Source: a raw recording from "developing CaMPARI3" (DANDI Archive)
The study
CaMPARI is a calcium sensor that violet light converts permanently from green to red while calcium is high. It also dims reversibly on binding calcium (opposite in sign to GCaMP). Candidate variants were expressed in mice with viral vectors and compared by two-photon imaging of visual cortex.

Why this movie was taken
One of many recordings made to compare variants. Living mouse phpV15-4 (P60, sex unknown) expresses CaMPARI1 variant 15 after retro-orbital injection of a PHP.N-capsid virus. Visual cortex, 130 µm deep by the recording's name, 950 nm, during visual stimulation of unstored type and timing. Left: fluorescence, fixed contrast. Right: same area, fall below each pixel's 85th percentile in the clip, in noise units (1 black, 13 white), so dimming looks white. Clip 0 to 59.6 s, 150 frames, raw frames 1-1800 of 9640, 12 averaged per frame (about 0.4 s). Crop 172x172 of 512x512 px, enlarged 2-fold; scale not recorded. Smoothed in time and space, more in space on the right; no stated motion or bleaching correction. Noise, movement, bleaching, stray light or vessel shadows can also show on the right. Crop and excerpt were placed using the authors' traces, so not a random sample. No violet-light times are given.

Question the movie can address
Does the sensor's fluorescence change during the clip, where and when, and is any change local or field-wide?

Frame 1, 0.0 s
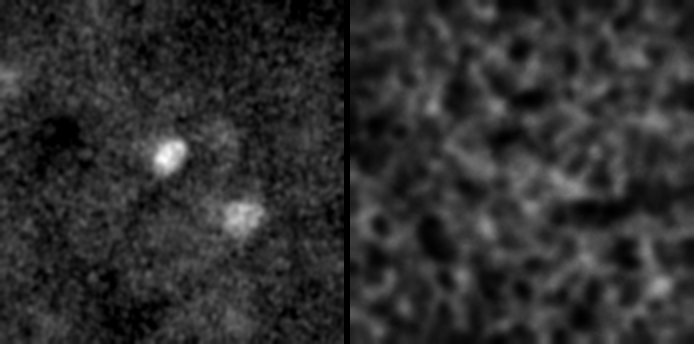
Neurons of superficial visual cortex, probably upper layer 2/3 at this depth, carry CaMPARI, in which a calcium-sensing calmodulin and its partner peptide are coupled to a photoconvertible fluorescent protein. When a neuron spikes, voltage-gated channels admit calcium, which binds the sensor and reversibly dims its unconverted form; pumps and exchangers then clear the calcium and fluorescence recovers. An active cell should therefore darken here. Permanent conversion also needs violet light, and none is documented for this clip. The recording tests whether visual drive produces dimming that this variant can report in a living animal.

Two cell bodies stand out, one compact and very bright, the other a dimmer, mottled soma nearby. They sit in faint, grainy fluorescence, probably neuropil plus out-of-focus cells. Brightness mixes sensor amount, focus and calcium, so the brighter cell is not necessarily the quieter one. A dark patch off to the side could be a vessel or an unlabelled cell.

The dimmer soma lies over a dark stretch of the dimming map, so it is near the top of its own range, consistent with low resting calcium. The brighter soma is hardly more dimmed than the tissue around it. The fine mottle resembles noise, but it rides on a signal raised across almost the whole field, so the tissue starts below its usual upper level for this clip. Raised neuropil calcium, focus or light level could each set that shared offset; nothing here yet indicates a local calcium response.

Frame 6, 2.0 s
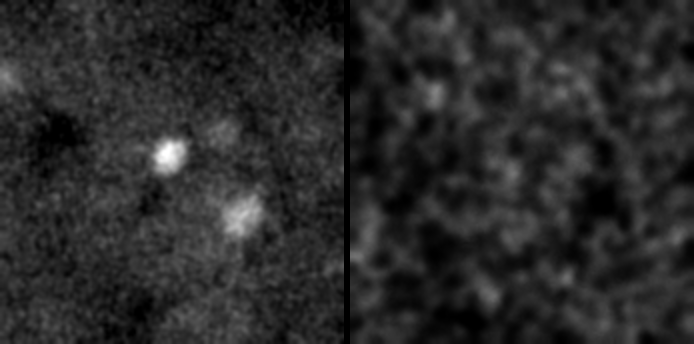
Neither of the two prominent neurons shows a calcium rise over these two seconds. The dimmer soma stays over a compact dark spot in the dimming map, so its CaMPARI remains near the top of its range, as expected if it is firing little and its pumps and exchangers are holding calcium low. The compact soma stays bright, with no dimming that matches its outline.

The surrounding tissue brightens slightly and its dimming signal weakens gradually across most of the field, the opposite of a spreading calcium response. Neuropil calcium could be falling after earlier activity, but a slight change in focus is at least as likely: a faint third cell beside the compact soma becomes clearer while the dimmer soma's outline changes from broad to taller, faster than a cell body would normally remodel. The few paler patches in the map match no clear cell, so they do not establish local activity.

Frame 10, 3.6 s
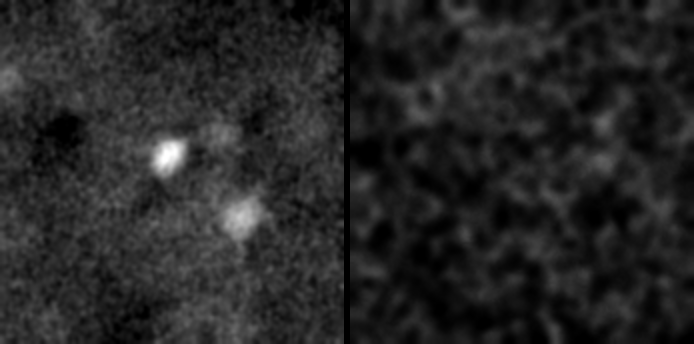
The two prominent neurons still show no calcium rise. The compact soma stays bright, and the dimmer soma keeps its low dimming signal, so both stay near the upper end of their own fluorescence. The dark spot over the dimmer soma is less distinct by 3.6 s, mainly because the surrounding tissue has also moved toward its high level.

That field-wide recovery continues the earlier trend. It could reflect falling neuropil calcium, but it crosses cells and background alike, so a slow focus or light-level change remains possible. A faint strand below the dimmer soma, perhaps a dendrite, brightens with the tissue and is easier to see, as a small focal shift or a shared fall in calcium would each produce. Neither soma clearly changes shape, so a focal shift has no support from the cell outlines here.

Two weak patches of dimming emerge at the end, between and to the side of the faint third cell and the dimmer soma. The upper one matches a darker gap beside the third cell rather than its soma. Local neuropil calcium is possible, but so are tissue movement, a vessel shadow or noise.

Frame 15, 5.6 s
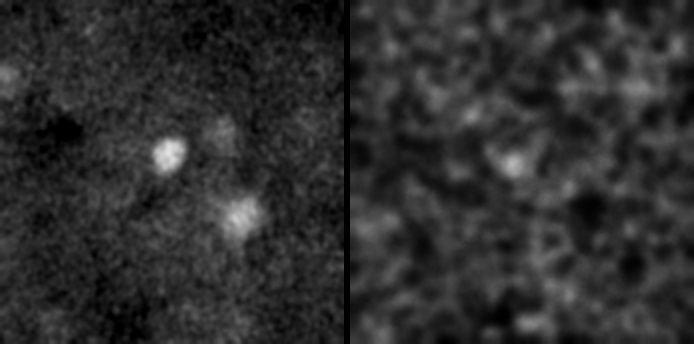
The compact bright neuron now gives the first dimming that overlaps a cell body, so it is probably taking up calcium. Its fluorescence starts to fall just after 4.0 s; dimming emerges at its lower edge around 4.4 s and covers much of the soma by 5.6 s, when its brightness above the surrounding tissue is down by about 15%. If this is calcium, firing has probably opened voltage-gated channels, and calcium is binding CaMPARI faster than pumps and exchangers can clear it.

The surrounding tissue turns at the same moment: after rising until 3.6 s it falls by about 2% by 5.6 s, and the strand below the other soma fades with it. Neuropil calcium driven by the same input would look like this, but a drop in light, a focal shift or blood absorbing more light would too. The neighbouring dimmer soma barely falls, so no uniform change explains the compact cell's much larger loss.

Movement is not excluded, since the dimming starts off-centre, but the compact soma neither shifts noticeably nor changes shape beyond its usual scatter. The two weak patches seen at 3.6 s do not develop, so they were probably noise.

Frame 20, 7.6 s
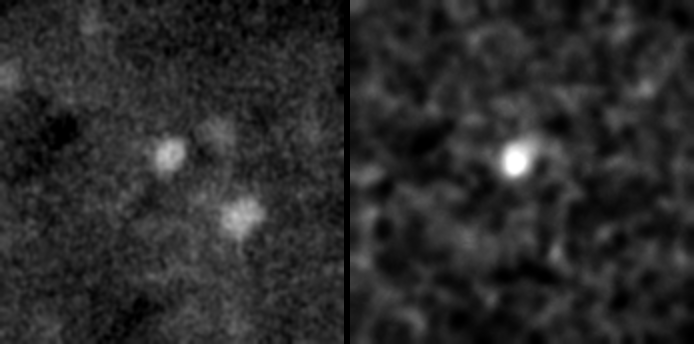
The compact neuron is now probably in a sustained calcium rise. Its dimming spreads from the lower edge across almost the whole soma, deepens steeply after 6.0 s and reaches the top of the display range by about 7.2 s, while its fluorescence falls to roughly that of its neighbour. At 7.6 s it has lost about a third of its brightness above the surrounding tissue. The gradual build-up suggests that repeated spikes add calcium faster than it is cleared, although slow sensor binding and temporal smoothing could also stretch the rise.

The tissue around it reaches its own low near 5.6–6.0 s and is already recovering while the soma still falls, and the neighbouring soma stays near its high level. The large response is therefore local, whatever dims the field. The soma's position and outline hold nearly steady as it darkens, which argues against sideways displacement, but a focal shift could still affect the compact cell more. Recovery to its earlier brightness would support reversible calcium binding, while lasting loss would point to bleaching, drift or conversion.

A thin line of dimming along the neighbour's near side peaks around 6.8 s, then fades. One-sided and away from the soma's centre, it is probably a slight displacement, though calcium in a neurite is possible.

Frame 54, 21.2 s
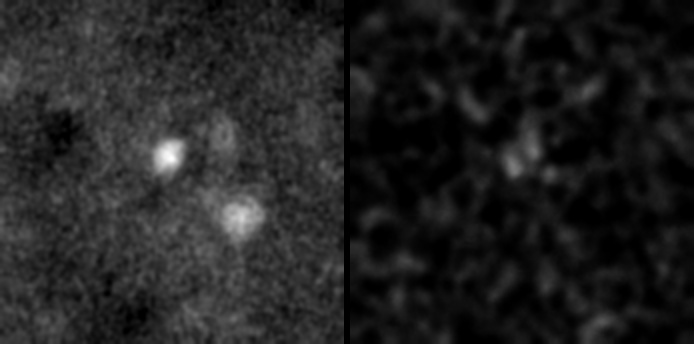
The compact neuron recovers from its large dimming, so the loss was reversible, but it does so in steps and then dims weakly again. By 11.6 s it has regained about half the loss; it sags at 13.2–13.6 s, then climbs to its pre-response brightness by 18.0 s. That fits calcium being pumped out and CaMPARI releasing it, with renewed firing on the way, and argues against bleaching or permanent conversion. In neurons the parent sensor, CaMPARI1, is known to release calcium slowly (PMC6202339), which could stretch the tail.

The tissue now shows a rhythm. Its fluorescence falls near 4, 12.5 and 20 s, about 8 s apart, by only a few percent each time, and the compact soma's new sag and late dimming coincide with the last two falls. Repeated visual trials are a likely cause: in comparable mouse recordings gratings ran for 4 s with 4 or 8 s of grey between (PMC9871923). Neuropil calcium would then dim the whole field, but gratings also lower the fluorescence of calcium-blind GFP in this cortex through blood absorption (PMC12119086), so the field signal is not proof of calcium.

The neighbour stays near its own high level, peaking near 20 s, so the first large drop remains specific to the compact cell. From 20.4 s the compact soma's dimming is patchy but overlaps the cell and persists to 21.2 s, so a small second response is possible.

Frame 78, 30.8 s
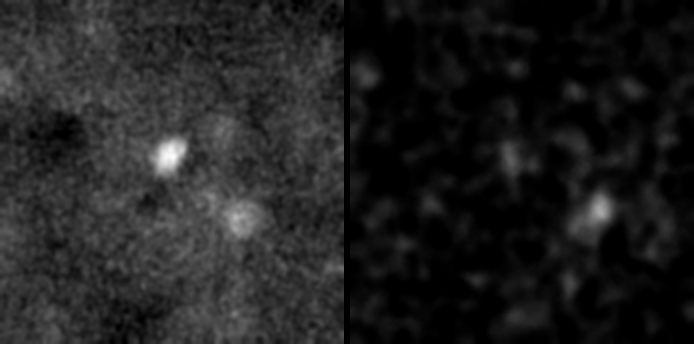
The neighbouring, dimmer soma now shows its first large drop in fluorescence, probably the start of a calcium rise. It loses about an eighth of its raw signal between 28.4 and 30.8 s, and the dimming spans it obliquely, strongest toward its upper edge. The tissue takes its next shared step down at 28.4–29.2 s, about 8 s after the last, but is already recovering while this soma keeps falling, so the cell adds something of its own to the shared change.

The compact neuron is not idle. It stays weakly dimmed until about 24 s, brightens past its earlier level by 28.0 s, then dims again from 28.8 s, losing about 12% of its excess over the surrounding tissue by 30.0 s before turning up. The neighbour also dips slightly at 22–23.6 s. Both cells therefore dim in step with the tissue, as neurons sharing periodic visual drive could, while their unequal depths suggest different tuning or recent firing.

The new dimming is uneven and the third cell also fades by 30.8 s, so a small focal shift or a blood-volume change remains possible until the neighbour's drop lasts or spreads.

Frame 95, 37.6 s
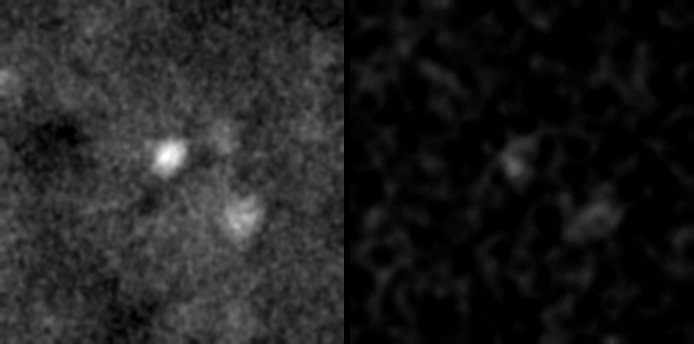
The neighbouring neuron probably had a calcium rise of its own and has cleared only part of it. Its fluorescence bottoms out at 31.2–32.4 s, when it has lost about a third of its brightness above the surrounding tissue, and dimming fills more of the soma. In proportion this rivals the compact neuron's first large response; it looks weaker in the map because the cell itself is dimmer. The tissue has largely recovered by 33.2 s while the soma is still clearly low, so the drop outlasts the field-wide change, which strengthens the calcium reading. The shifting lobes still allow some movement, though the soma's position stays nearly fixed.

The soma brightens quickly until 34.8 s, then levels off below its earlier height through 36.4 s. Residual calcium, continued firing or slow release by the sensor could hold it there.

From 36.4 s the next shared step arrives, again about 8 s after the last. The tissue falls by less than 2%, but the compact soma loses about 13% of its excess over the tissue by 37.6 s, and the neighbour begins to fall again. Small somatic calcium rises on top of a common field signal would fit, whether that signal is neuropil calcium, blood absorption or focus.

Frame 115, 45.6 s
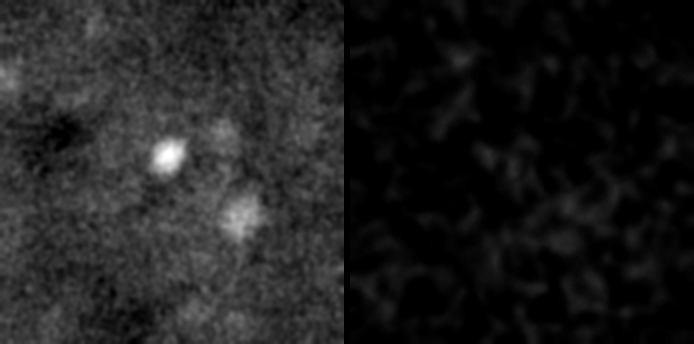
The neighbouring neuron probably had a second calcium rise before it had fully cleared the first. It keeps falling after 37.6 s, to a low at 39.6–40.0 s about 30% below its 27–28 s brightness relative to the tissue, although part of that was carried over from the first rise. The surrounding tissue brightens through the same period, so shared light or blood absorption cannot produce the drop. It then recovers to near its earlier level by 43.2 s. A few more spikes, followed by calcium extrusion and release from CaMPARI, would fit this course. The dimming narrows to a wedge smaller than the soma, however, so slight movement may contribute.

The compact neuron has recovered most of its dip by 39.2 s, sags slightly again at 40.0–40.8 s while the tissue rises, and is bright by 42.4 s. That second sag is too small to read as a response with confidence.

From 44.4 s the tissue takes another step down, again about 8 s after the last, and by 45.6 s both somata have dimmed with it by a few percent. The dimming is patchy and outlines neither soma, so most of it is probably the shared signal rather than a separate response in either cell.

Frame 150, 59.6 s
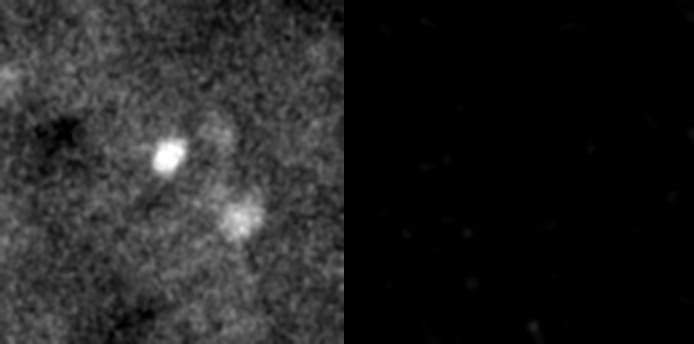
Both prominent neurons are probably back at low calcium, with CaMPARI mostly in its bright, calcium-free form. They first stay slightly dimmed, with the neighbour low until about 48 s, then reach high levels by 50.8 s together with the tissue. The last field-wide fall begins near 52 s, still on the 8 s rhythm, and carries both somata down by no more than the tissue around them.

The compact soma then dips briefly on its own at 55.2–56.4 s, losing about 10% of its excess over the tissue while the tissue is brightening. A small calcium rise is possible, but one short, faint episode could also be slight movement. By 58.8 s cells, tissue and the strand below the dimmer soma are all at or near their brightest.

Both somata end brighter than they began, so neither lost its sensor signal lastingly. That argues against substantial bleaching or photoconversion, although the tissue has risen too, and a gain in focus or light could hide a small loss.

Over the clip, the compact cell's first drop and the neighbour's drops near 32 and 40 s are the strongest evidence for local calcium; the smaller somatic dips largely follow the field. The rhythm suggests visual trials, but without stimulus times none can be tied to visual drive.

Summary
Neurons in superficial mouse visual cortex carry CaMPARI, whose unconverted form dims as calcium binds after spiking and brightens as pumps and exchangers remove it. At first neither prominent soma responds. Just after 4.0 s the compact neuron dims, and by 7–8 s it has lost about a third of its brightness above the surrounding tissue, probably because repeated spikes load it with calcium faster than it is cleared. It recovers in steps, with a sag at 13–14 s, to its earlier level by 18 s. Smaller dips follow at about 20–24, 29–31, 37–38, 45–48 and 56 s.

The neighbouring neuron keeps bright through that response. It then loses a similar share, about a third, at 31–32 s, recovers only partly, and falls again to a low near 40 s before recovering by 43 s.

The tissue dims by a few percent seven times, about every 8 s, and most of the compact cell's smaller dips follow these steps. Cells and tissue also drift brighter over the minute. Both somata end bright, with no evidence of lasting sensor loss.

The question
Partly answered. Fluorescence clearly changes, both locally and field-wide. The local changes are the compact soma's drop from 4.0 s, deepest at 7–8 s and reversed by 18 s, and the neighbour's drops near 32 and 40 s. Each is far larger than the change in the surrounding tissue and continues while that tissue is recovering. The somata stay nearly fixed in position, so calcium is the best explanation, although a focal shift is not excluded.

The field-wide changes are a slow rise and falls that begin near 4, 12, 20, 28, 36, 44 and 52 s. Their regularity suggests repeated visual trials: comparable recordings used 4 s gratings with 4 or 8 s of grey (PMC9871923). Without stimulus times the movie cannot show that vision caused any response. Neuropil calcium and blood absorption, which makes even calcium-blind GFP dim during gratings (PMC12119086), could both produce the field signal.

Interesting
1. The 8 s rhythm belongs to the whole field rather than to one cell. Another recording from this mouse at a shallower depth and one from a second mouse show the same period, while others show it weakly or not at all. The full recording, at about 30 raw frames per second, would hold about 40 such cycles, as eight directions shown five times would need, though that is a guess. Confidence is high for the rhythm, moderate for a stimulus origin and low for calcium as its cause. Stimulus logs and a calcium-blind fluorophore would separate these.

2. The two neurons make similar-sized responses at different times, the compact one in the first cycle and the neighbour in the fourth and fifth. If each cycle shows a different direction, the cells may differ in tuning; spontaneous firing and local focus shifts are alternatives. Confidence is moderate for separate responses and low for tuning. Aligning later repeats to stimulus order, with motion-corrected traces, would test it.

3. Cells and background drift toward higher fluorescence, the opposite of bleaching. This clip is the first minute of its recording, and later excerpts from this and other mice drift much less, so settling of focus, light level, sensor photochemistry or brain state is likely. Confidence is moderate for settling and low for any one cause. Focal stacks and a laser-power record would help.

